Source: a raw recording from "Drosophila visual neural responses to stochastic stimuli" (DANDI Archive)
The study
The authors manipulate ion channel expression in single neuron types of the fly motion-detection circuit, to ask how the timing of excitatory and inhibitory inputs to the direction-selective T4 and T5 cells sets speed tuning.

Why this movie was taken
It is one of many recordings of the responses of individual cell types, with and without channel manipulation; this clip was not chosen for what it shows and may be uneventful. It shows the optic lobe of a living female Drosophila melanogaster by two-photon microscopy (930 nm). Mi1 neurons, excitatory medulla inputs to T4, carry GCaMP6f (brighter when calcium rises) and a dominant-negative eag potassium channel. One greyscale fluorescence panel, 195 frames, 0 to 59.69 s, about 0.31 s apart. Each frame averages 4 raw frames (317-1096 of 10105), so fast changes are blurred. Times assume 13 Hz; the series header says 3 Hz, taken to be an error. Visual stimuli were used in the session, but their content and timing here are not stored. Horizontal stripes or uniform flicker are probably stray stimulus light. Frames appear already motion-corrected, which can leave jumps or black margins; bleaching is not corrected. Contrast is fixed, with 1 px smoothing; scale and orientation are unknown.

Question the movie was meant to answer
How does calcium in Mi1 neurons vary over time during visual stimulation when eag channel function is manipulated in these cells?

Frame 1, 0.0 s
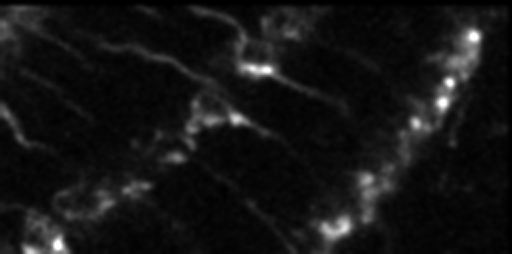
Mi1 neurons relay light increments through the columns of the fly medulla, and parts of several cells lie in this plane. Their thin neurites run roughly parallel across the neuropil and connect two bands of arbor: loose, looped branches midway along, and a denser row of beaded swellings farther along. From known Mi1 anatomy, these are probably the M5 arbors and the M9-10 terminals, where Mi1 contacts T4 dendrites, though orientation is not given.

In other work, photoreceptors inhibit L1, whose glutamate in turn inhibits Mi1. When light rises, L1 hyperpolarises and releases less, so Mi1 depolarises and calcium enters; its terminals probably release acetylcholine that excites T4. L1 is not the only route: Mi1 keeps its light response when it alone loses the glutamate receptor GluClα, and GABA also shapes it (PMC6845231). Eag, a voltage-gated potassium channel, should help repolarise the cell. The dominant-negative subunit is meant to weaken that current, which could prolong or enlarge Mi1 responses and so shift the timing of T4's excitatory input.

At this moment GCaMP6f signal is strongest in a few terminal swellings and in patches of the middle arbor, while the connecting neurites are dim. The swellings may hold more calcium, but they may also simply pack more indicator-filled cytoplasm into the plane. One frame cannot separate these, or show whether Mi1 is at rest or already responding; only changes over time will.

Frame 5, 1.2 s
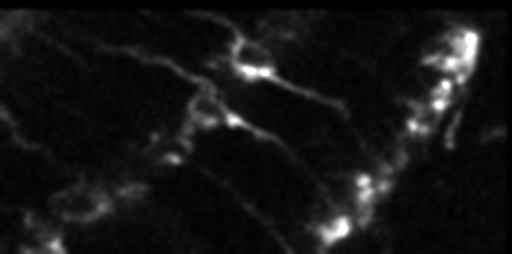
Mi1 terminals at both ends of the deep row probably gain calcium under steady light, since the faint uniform background that stray stimulus light would add stays constant. The opposite terminal brightens by nearly half within 0.3 s. The end terminal's tip rises by about 40% to 0.6 s and then slips slightly, while the adjoining arbor doubles and the side branches triple by 1.2 s. The two neighbouring beads gain less, up to about a quarter, so the row responds broadly but unevenly.

Calcium entering a depolarised terminal and spreading or accumulating in its finer branches could produce this sequence, as could branches with different input.

Over the same second a ring-like arbor and an outlying neurite on the distal side fade by about 40%, as brief, transient responses to an earlier light increment would, while a thin process beside the end terminal brightens almost threefold. Such opposite changes could also come from a slight tilt of the tissue, but the main outlines stay in place and the sideways shift is tiny. Calcium is therefore the likelier main cause, with refocusing not excluded. A weakened eag current could help calcium stay high, but nothing here isolates it.

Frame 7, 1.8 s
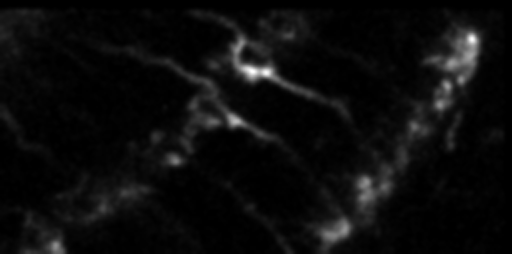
The light goes off and calcium in the Mi1 terminals falls. The faint uniform background, which is probably stray stimulus light, drops almost to nothing within one frame between 1.5 and 1.8 s. The deep terminals lose their signal over that same step but more gradually, as calcium clearance reported by GCaMP6f should. Opposite terminal, beads and end terminal lose roughly a third to a half, with their outlines unchanged.

A light decrement depolarises L1, whose extra glutamate inhibits Mi1 and cuts calcium entry; in other work, activating L1 with light lowers calcium in Mi1's deep layers (PMC6079023).

The end terminal and its neighbouring beads had already slipped by about a fifth or more from their peaks before the light went off, so part of their fall is adaptation during steady light. The brightest middle arbor instead climbs until 1.5 s and loses only about a fifth by 1.8 s, although the neighbouring middle arbor already loses 30%. Output terminals and middle arbors therefore seem to follow the same light with different time courses. Without a control, neither can be tied to weakened eag.

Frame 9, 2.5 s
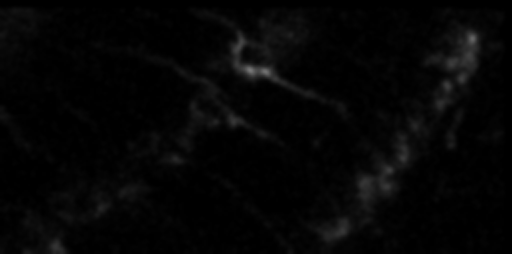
Calcium keeps falling throughout the visible Mi1 arbors while the light stays off. The middle arbors lose about 40 to 50% by 2.2 s and a similar share of the remainder by 2.5 s, along with their neurites and both ends of the deep row. The uniform background is already at its floor, so the light changed in one step whereas the cells fade over most of a second; this excludes a drop in fluorescence excitation, which would dim everything at once, and fits calcium being pumped out while L1's glutamate holds Mi1 hyperpolarised.

Terminals do not lead uniformly. Several deep beads and the opposite terminal reach half of their lit signal about 0.3 s after the last lit frame, but the end terminal needs about 0.45 s, like the middle arbors.

Swellings midway along the deep row dim by about a fifth to a third over this interval, much less than their neighbours. They probably contain much resting signal, or belong to columns that respond weakly. The weakened eag current does not prevent the fall, but only a control could show whether it slows it.

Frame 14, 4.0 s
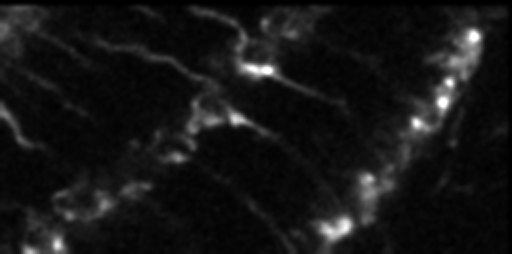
Calcium rises through the Mi1 cells in two steps, and only the second coincides with the return of light. After a low point near 2.8 to 3.1 s, the brightest middle arbor doubles by 3.4 s, together with an outlying neurite, a small middle arbor and a bead cluster near the opposite terminal, while the background is still dark. These cells may be rebounding as L1's response to the decrement wanes and its glutamate inhibition eases; a local light change too faint to register in the background, or a slight movement, could also do it.

The background climbs part way at 3.7 s and is fully up at 4.0 s. Over that step the neighbouring middle arbor, its long neurite and both end terminals, which had stayed dim, brighten about four- to sixfold. This is the light-increment response expected of Mi1: L1 hyperpolarises, inhibition lifts, Mi1 depolarises and calcium enters arbor, neurite and terminal together.

The end terminal thus follows the light off and on again, which makes calcium the main cause of its changes. How eag shapes the onset cannot be read without a control.

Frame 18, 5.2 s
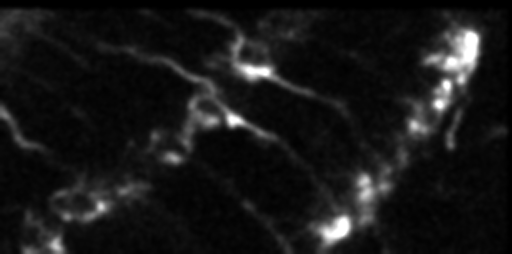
Mi1 terminals build up and hold calcium while the light stays on. The background remains at its high level from 4.0 to 5.2 s; over that time the end terminal's tip rises by about half to 4.6 s and then eases slightly, while its side branches climb threefold and are still rising. The opposite terminal gains about a third and stays there, and the neighbouring beads peak by 4.9 s and begin to slip.

The middle arbors change less. The brightest stays almost flat, the neighbouring one gains about a third by 4.3 s and then holds. Sustained relief from L1 inhibition would maintain calcium entry in this way, and the early slip in the beads suggests that some terminals adapt to constant light.

The thin process beside the end terminal again brightens, more slowly than the terminal, and a ring-like arbor again fades from an initial peak. Both repeat what happened earlier under steady light, so they may be slow and transient light responses of fine branches rather than tilt, although refocusing could still add to them. A sustained signal under sustained light is no measure of weakened eag without a control.

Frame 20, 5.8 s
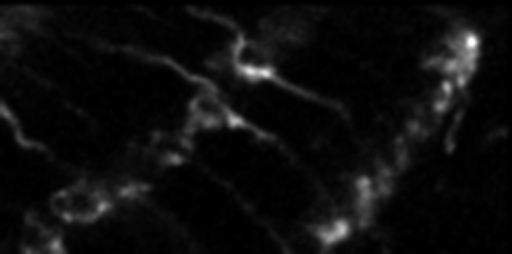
The light goes off again and the Mi1 cells begin to lose calcium, just as they did after the first decrement. The uniform background is still high at 5.5 s and near its floor at 5.8 s. The terminals, however, start falling earlier: the end terminal is down 14% by 5.5 s and the third bead along the row by 40%, while the light is still on. This early part is probably adaptation to steady light, and the steeper loss by 5.8 s is the response to darkness, when L1 renews its glutamate inhibition.

By 5.8 s the opposite terminal and the beads have lost about half or more of their 5.2 s signal, and the end terminal about a third. The brightest middle arbor has lost about 30%, its neighbour about 35%, and an outlying neurite about a fifth. The order is therefore graded across cells, with inner beads fastest, rather than a simple lead of all terminals over all middle arbors.

The branches keep their outlines and the thin process fades with the terminal, which suits a calcium fall better than refocusing. No eag effect can be read without a control given the same light steps.

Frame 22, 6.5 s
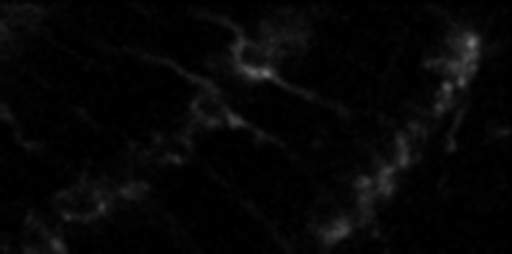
Calcium falls throughout the Mi1 cells as darkness continues. The middle arbors and neurites lose most of their signal now: the brightest arbor drops by over 40% by 6.2 s and a further third by 6.5 s, the neighbouring arbor falls by about 70% over the interval, and the outlying neurite, little changed at 5.8 s, loses over half by 6.2 s. The end terminal declines at a similar, steady rate. Branches fade along unchanged courses, which favours calcium clearance over drift.

This fall follows the light decrement just as the first did about 4 s earlier, so the cells are following a repeated dark phase in which L1's glutamate keeps Mi1 inhibited. The uniform background reached its floor in one step while the cells take most of a second, which rules out a loss of excitation.

Swellings midway along the deep row dim by up to a quarter by 6.2 s and then level off, so they are weakly modulated rather than spared. Calcium still clears quickly despite the weakened eag current; only a control would show whether it is slowed.

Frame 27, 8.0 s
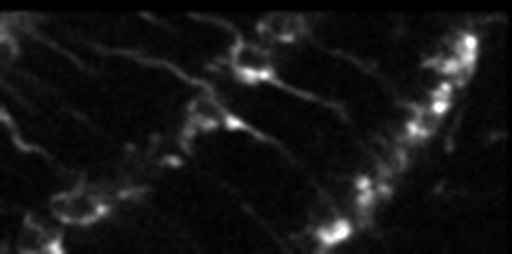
Mi1 calcium again rises in two steps, a small one in darkness and a large one when the light returns. After a low point near 6.8 to 7.1 s, the ring-like arbor and the outlying neurite more than double by 7.4 s, and a bead cluster near the opposite terminal nearly doubles, while the background is still dark. The brightest middle arbor gains only slightly. As before, weakening inhibition from L1 late in the dark phase could let these cells recover first, though a small sideways movement of the tissue at this time may contribute.

The background rises part way at 7.7 s and is up by 8.0 s. Two deep beads and the brightest arbor respond by 7.7 s; by 8.0 s the end terminal has increased about fivefold, and the neighbouring arbor, its long neurite and the opposite terminal three- to fourfold. Light thus triggers a near-simultaneous increment response across columns by relieving L1's inhibition.

Swellings midway along the deep row join in, gaining about half or more between 7.7 and 8.0 s, so the whole row responds. The end terminal brightens far more than the thin process beside it. The steepness of the rise cannot be credited to weakened eag without a control.

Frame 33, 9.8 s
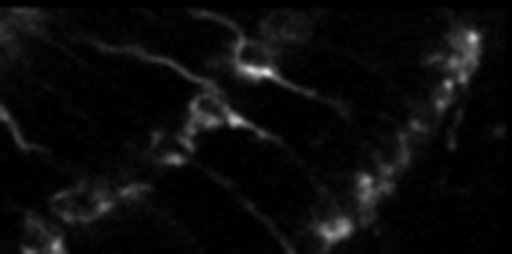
Calcium in the deep Mi1 terminals declines while the light is still on, then drops further when it goes off. The background stays high to 9.5 s and falls to near its floor at 9.8 s, about 4 s after the previous decrement.

The end terminal and opposite terminal peak around 8.3 to 8.6 s. Along the row, the third bead from the end terminal weakens first and is below half by 9.2 s, the next bead follows closely, and the bead nearest the end terminal and the end terminal itself hold longest. By 9.5 s, with the light unchanged, the inner beads keep only about 40% of their peak and the end terminal about 70%. The decline during light is deeper than in the two earlier light phases, so these output sites probably adapt to steady light, and perhaps more so with repetition. Local inhibition, or local calcium clearance, could set the different rates.

The middle arbors mostly hold a plateau under the same light, so adaptation seems stronger in the terminals. The thin process rises to 8.6 s and then fades ahead of light offset; the outlying neurite does the opposite, so a slight tilt may contribute. Eag could shape this decline, but no matched control is available.

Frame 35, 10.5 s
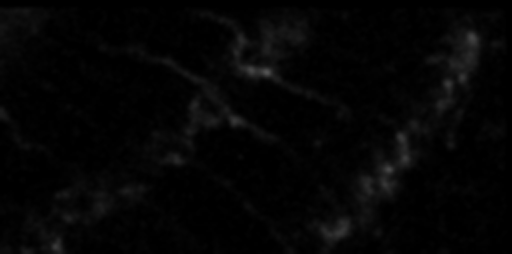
Calcium clears across the Mi1 cells in this plane while the light is off, as middle arbors and neurites join the fall that had begun in the deep terminals during light. The background is already at its floor. The middle arbors lose about half their signal by 10.2 s and about half of the remainder by 10.5 s, a plausible rate for GCaMP6f decay as calcium is pumped out.

Separate middle arbors fall in step, along with their neurites, as expected when one light decrement reaches many columns at once and L1's glutamate inhibits each Mi1. Counted from the last lit frame, the terminals and middle arbors reach half of their lit signal at similar times, about 0.3 to 0.5 s, so the apparent lead of the terminals comes mostly from their earlier adaptation.

Swellings midway along the deep row also dim, but by only about 15 to 30%. They may respond weakly or carry a high resting signal. The ring-like arbor loses its upper rim as it fades. Calcium still falls quickly despite the weakened eag current; whether it is slowed needs a control.

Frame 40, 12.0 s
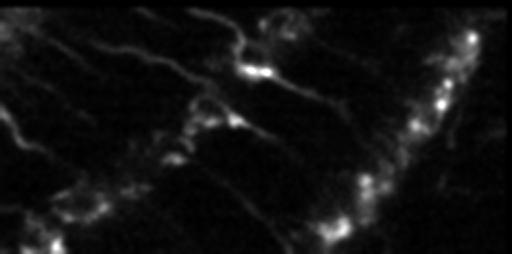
Mi1 calcium rises in two steps for the third time, the first in darkness and the second when light returns at a lower level than before. From 11.1 s the brightest middle arbor, the outlying neurite and one bead cluster in the deep row gain signal, and the arbor more than doubles by 11.4 s, while the background is still at its floor. The early group is much the same as at 3.4 s, so these cells probably recover from inhibition before the others, perhaps because L1's response to darkness fades or their resting drive is higher.

The background starts to rise at 11.7 s and reaches only a little over half of its earlier lit level at 12.0 s. The neighbouring middle arbor, its long neurite and the terminals at both ends of the row stay dim until then and brighten about four- to sixfold by 12.0 s. This dimmer increment therefore still drives a strong response, in keeping with Mi1 signalling light change rather than absolute level.

Swellings midway along the deep row rise by about 40 to 50% over the last step, and the thin process doubles from a low base. The abrupt onset is no measure of weakened eag without a control.

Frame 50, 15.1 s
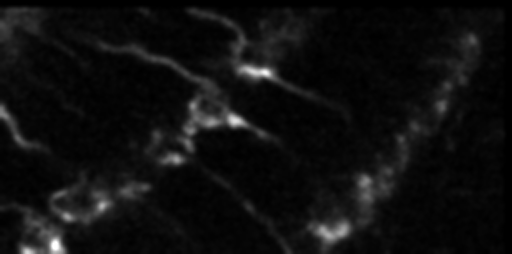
The deep Mi1 terminals adapt to continuing light. The background now stays at its intermediate level, without the dark phase that ended each earlier light period, yet the end terminal, its side branches and neighbouring beads peak at 12.3 to 12.9 s, weaken by 13.5 s and fall to a quarter or less of their peak by 15.1 s. The opposite terminal loses less, ending near half. A decline without a light decrement points to adaptation of Mi1 or its inputs, or to growing inhibition at the terminals, rather than to renewed L1 release triggered by darkness.

The middle arbors behave differently. The brightest falls from its onset peak by about 40% by 14.5 s and partly recovers by 15.1 s; the neighbouring arbor holds a plateau throughout, and a ring-like arbor slowly strengthens. The light response therefore stays in the middle arbors while it fades from the end terminals, as if calcium is regulated separately in the two compartments, although these may belong to different cells.

The thin process rises and fades with the end terminal. A slight tilt could exaggerate these opposite trends, but the branches keep their course. The slower decay cannot be assigned to weakened eag without a control.

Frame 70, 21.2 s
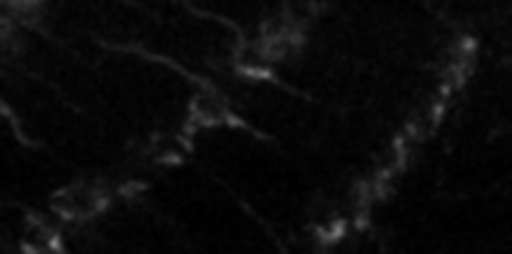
Mi1 calcium slides to a lower level but keeps producing brief, shared peaks. The middle arbors and the cluster near the opposite terminal are highest near 16.3 s. They drop by 17.2 s, rebound at 17.8 s, reach a low at 18.5 s, then rise together with the end terminal and its beads at 19.4 s and again, more weakly, at 20.6 s. The end terminal, dim since about 15 s, triples over its recent level at 19.4 s.

The background held steady until 16.9 s but now flickers irregularly, dimming at 17.2 and 18.5 s and brightening at 17.5, 19.1 and 20.3 s. Each of these brightenings is followed within about 0.3 s by a population peak, as expected if light increments relieve L1's inhibition. The regular dark and light steps have probably given way to a randomly varying stimulus, with smaller increments and so smaller, briefer responses; adaptation may lower the mean as well.

From about 20 s the fine structure of the image changes: distal neurites fade and a diffuse arbor beside the brightest one becomes clearer. A depth shift therefore contributes to the lower level in the middle arbors. The slow decline is no measure of weakened eag.

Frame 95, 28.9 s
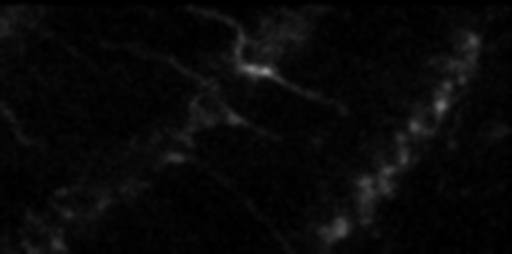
Mi1 calcium shows several brief rises that involve different mixes of cells. At 22.2 to 22.8 s the end terminal and its nearest bead more than double and then fall by 23.7 s with little change in the middle arbors and no clear flicker of the background, so local input to those columns is likely. At 24.0 s, when the background brightens, the end terminal, beads, opposite terminal and middle arbors rise together.

The brightest middle arbor then climbs on its own from about 49 to 140 arbitrary units between 23.7 and 26.2 s, while the end terminal weakens, as expected if light in its own column is relieving L1's inhibition. At 27.1 s, with another brighter background frame, it is joined by the neighbouring arbor and the opposite terminal. The background dims at 27.4 s and nearly all cells fall to a low by 27.7 s. The end terminal hardly shares that peak.

By 28.0 s the second deep bead triples and stays high, and the brightest arbor partly recovers, while the neighbouring arbor and outlying neurite remain dim at 28.9 s. Columns therefore receive partly independent light changes on top of shared ones. No eag effect can be read without a control.

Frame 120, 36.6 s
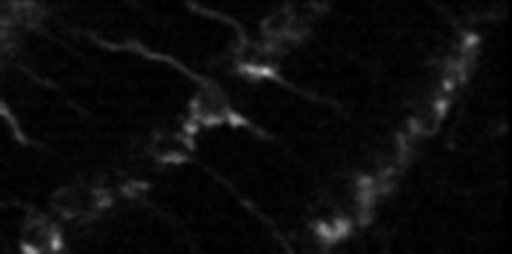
Mi1 calcium rises in two stages after a low spell at about 30 to 31.7 s. The end terminal and its nearest bead triple to a peak at 32.6 s with little change in the middle arbors. As they fall by 34.2 s, the opposite terminal, the neighbouring middle arbor and its long neurite climb to about twice their earlier level, reaching a maximum near 34.2 to 34.5 s. The uniform background stays nearly flat throughout, so total light hardly changes; local light increments moving between columns, each relieving L1's inhibition, could produce this order, as could activity not driven by the stimulus.

The second elevation is not continuous. The neighbouring arbor and the opposite terminal fall to less than half between 35.4 and 36.0 s and the brightest arbor by almost a third, and all of them recover to about their earlier level by 36.6 s. Several cells sharing such a dip within 0.6 s suggests a brief common inhibition or light change that the background does not register.

Calcium therefore clears rapidly here too, which argues against a long response caused by slow repolarisation. The end terminal stays at an intermediate level. The strong recovery of the neighbouring arbor shows that bleaching is at most a minor part of the earlier decline.

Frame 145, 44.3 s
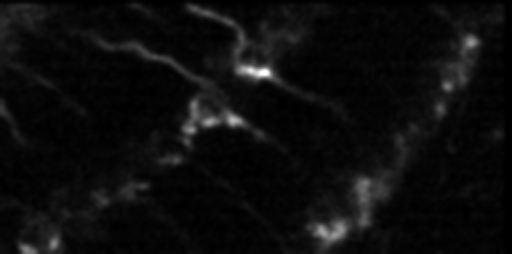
Mi1 cells respond to individual flickers of light while their calcium first falls and then rebuilds. The middle arbors drop steeply from 36.6 s to a low at 37.5 s, as the background dims at 37.2 s. At 37.8 s the background brightens sharply and nearly every arbor and terminal jumps about two- to threefold in that one frame, as a light increment relieving L1's inhibition should do. The signal then decays over about 2 s to its lowest level near 40.3 s.

A second bright flicker at 40.6 s is followed by a shared but brief rise at 40.9 s, strongest in the brightest arbor and the second deep bead. A larger rise follows at 42.5 to 42.8 s: the end terminal and its nearest bead more than double, then fall by 43.1 s, while the brightest middle arbor doubles and reaches its highest level of the interval at 44.3 s. No flicker of similar size precedes it, so local input probably adds.

The outlying neurite and ring-like arbor stay dim near 43.1 s and partly return by 44.3 s. Between about 37 and 41 s the image also shifts and its fine structure changes, so movement probably exaggerates the low spell. The rise cannot be credited to eag without a control.

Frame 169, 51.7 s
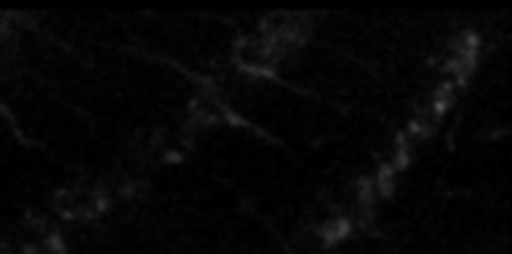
Mi1 calcium stays high briefly, clears, and then follows light flickers at a lower level. The middle arbors are strongest near 45.2 s. The neighbouring arbor and the outlying neurite fade by 46.8 s, and the brightest arbor holds to 47.1 s before losing over half its signal by 48.0 s. Its neurite fades along an unchanged course, which favours calcium clearance, and the background is fairly steady until the last part of this fall, so input local to that column probably weakened first.

At 50.2 s the background brightens and the end terminals, beads, neighbouring arbor and brightest arbor all peak in that frame, by about 30 to 130%, then decline over the next 0.6 to 0.9 s. This is a brief shared response to a light increment that relieves L1's inhibition, weaker in the formerly brightest arbor.

The background then dims at 51.4 s and is still low at 51.7 s, and nearly all Mi1 arbors reach a common low by 51.7 s, as expected when a decrement renews L1's glutamate release. The neighbouring arbor's loop nearly vanishes while mid-row swellings, which are weakly modulated, persist. The weakened eag current did not prevent either decline; without a control, any slowing is unreadable.

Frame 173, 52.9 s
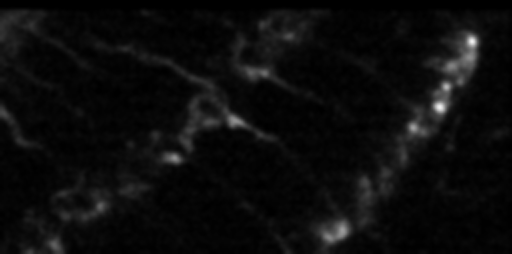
Calcium rises through most visible Mi1 cells almost together as the light recovers. The background climbs from its dim level at 51.4 to 51.7 s back to an average level at 52.0 s. The end terminal, its side branches, both middle arbors and their neurites gain signal by 52.0 s and more by 52.3 s, roughly doubling in the beads and end terminal or more. A light increment shared by many columns does this by hyperpolarising L1 and so relieving its inhibition of Mi1.

After a brief pause, the cells diverge. By 52.9 s the bead second from the end terminal and the one beyond it gain over 60% more, and the neighbouring arbor strengthens further, while the formerly brightest arbor has slipped about a fifth below its 52.3 s level. The background is steady over these frames, so local column inputs, or differing adaptation, probably add to the shared rise.

Mid-row swellings rise slightly with the rest. The neighbouring arbor's loop returns in place alongside its neurite, and the thin process gains much less than the end terminal, both of which favour calcium over refocusing. No eag effect is readable without a control.

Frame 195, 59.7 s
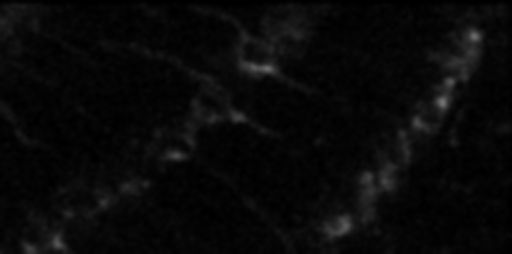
Mi1 calcium declines from its 52.9 s peak in the terminals, rises once more in other cells, and then falls nearly everywhere. The end terminal and beads dip at 53.2 s, recover at 53.5 s and lose about half by 54.5 s. The neighbouring middle arbor, its long neurite, the opposite terminal and the brightest arbor then climb to a peak at 55.4 to 55.7 s, when the neighbouring arbor has about doubled its 55.1 s level, and the end terminal gains only slightly. The background hardly changes, so this probably reflects light increments local to those columns, each relieving L1's inhibition.

The same cells fall from 56.0 s; the neighbouring arbor is down by about 60% at 56.9 s, and the end terminal follows as the background dims at 56.9 to 57.2 s. A bright flicker at 57.5 s brings a small rise in the end terminal and deep beads and almost none in the neighbouring arbor. Most cells are low at 58.5 to 58.8 s.

By 59.7 s the end terminal, its beads and the brightest arbor regain some signal while the neighbouring arbor stays dim, which argues against bleaching alone. The image shifts in the last frame, so movement may contribute. Without a control given the same stimulus, none of these changes can be credited to weakened eag.

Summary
Mi1 neurons carry light-increment signals to T4. In other work, light hyperpolarises L1, so less glutamate reaches Mi1, which depolarises and lets calcium enter; other inputs, including GABA, contribute (PMC6845231). Eag potassium current should help end that depolarisation; here it is meant to be weakened.

The faint uniform background reports stray stimulus light, and it gives part of the missing timing. Light was off at about 1.8 to 3.4, 5.8 to 7.4 and 9.8 to 11.4 s and on in between, a 4 s cycle. Mi1 calcium followed it: most arbors fell to half within about 0.3 to 0.5 s of the last lit frame and jumped several-fold when light returned at 4.0, 8.0 and 12.0 s. From 12 s the light stayed at an intermediate level, and the end terminals adapted to a quarter or less of their peak by 15 s while the neighbouring middle arbor held. From about 17 s the light flickered irregularly, and responses became smaller, briefer and partly cell-specific. Depth shifts near 20 s and movement at 37 to 41 s distort some later levels, but cells still brightened late, so bleaching was not the main cause of dimming.

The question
The movie answers this in part. Eag-manipulated Mi1 neurons still respond to light increments and lose calcium after decrements, best seen in the dark-to-light steps at 4.0, 8.0 and 12.0 s and the falls from 1.5 to 2.5 and 5.5 to 6.5 s. During the later flicker, calcium weakly tracks total light with a lag of 0 to 0.3 s, most clearly in the middle arbors and the opposite terminal; clear examples are the rises at 37.8 and 50.2 s and the low at 51.7 s.

These speeds depend on the 13 Hz rate, which the round 4.0 s light cycle supports. The spatial pattern of the stimulus remains unknown. The available control clips contain no such dark and light block, so neither slowing nor enlargement of the response can be assigned to eag.

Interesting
1. Deep terminals decline during steady light while most middle arbors hold. In the third light phase two inner beads keep about 40% of their peak by the end, against about 74% in the first, and after 12 s the end terminal fades almost completely. Mi1's output sites may adapt, or receive local inhibition that grows. I am fairly sure of the decline, but not that both compartments belong to one cell. Imaging whole single Mi1 cells during long light steps, with a calcium-insensitive label, would test it.

2. Some cells recover in darkness. The brightest middle arbor doubles by 3.4 s and again by 11.4 s, before the background shows any light, whereas the end terminals wait for the light. L1's response to darkness may fade, releasing these Mi1 cells early, though local light or slight movement is possible; my confidence is moderate. Longer dark periods with L1 imaged alongside would separate these.

3. Once the light flickers, neighbouring cells often diverge with no change in total light, as near 22.5, 26, 32.6 and 55.7 s. A spatially random stimulus seen by different columns is the likeliest cause, but spontaneous activity or behavioural state could contribute. Mapping each cell's receptive field from the stored stimulus, in control and manipulated flies, would test this and reveal any eag effect on response timing.

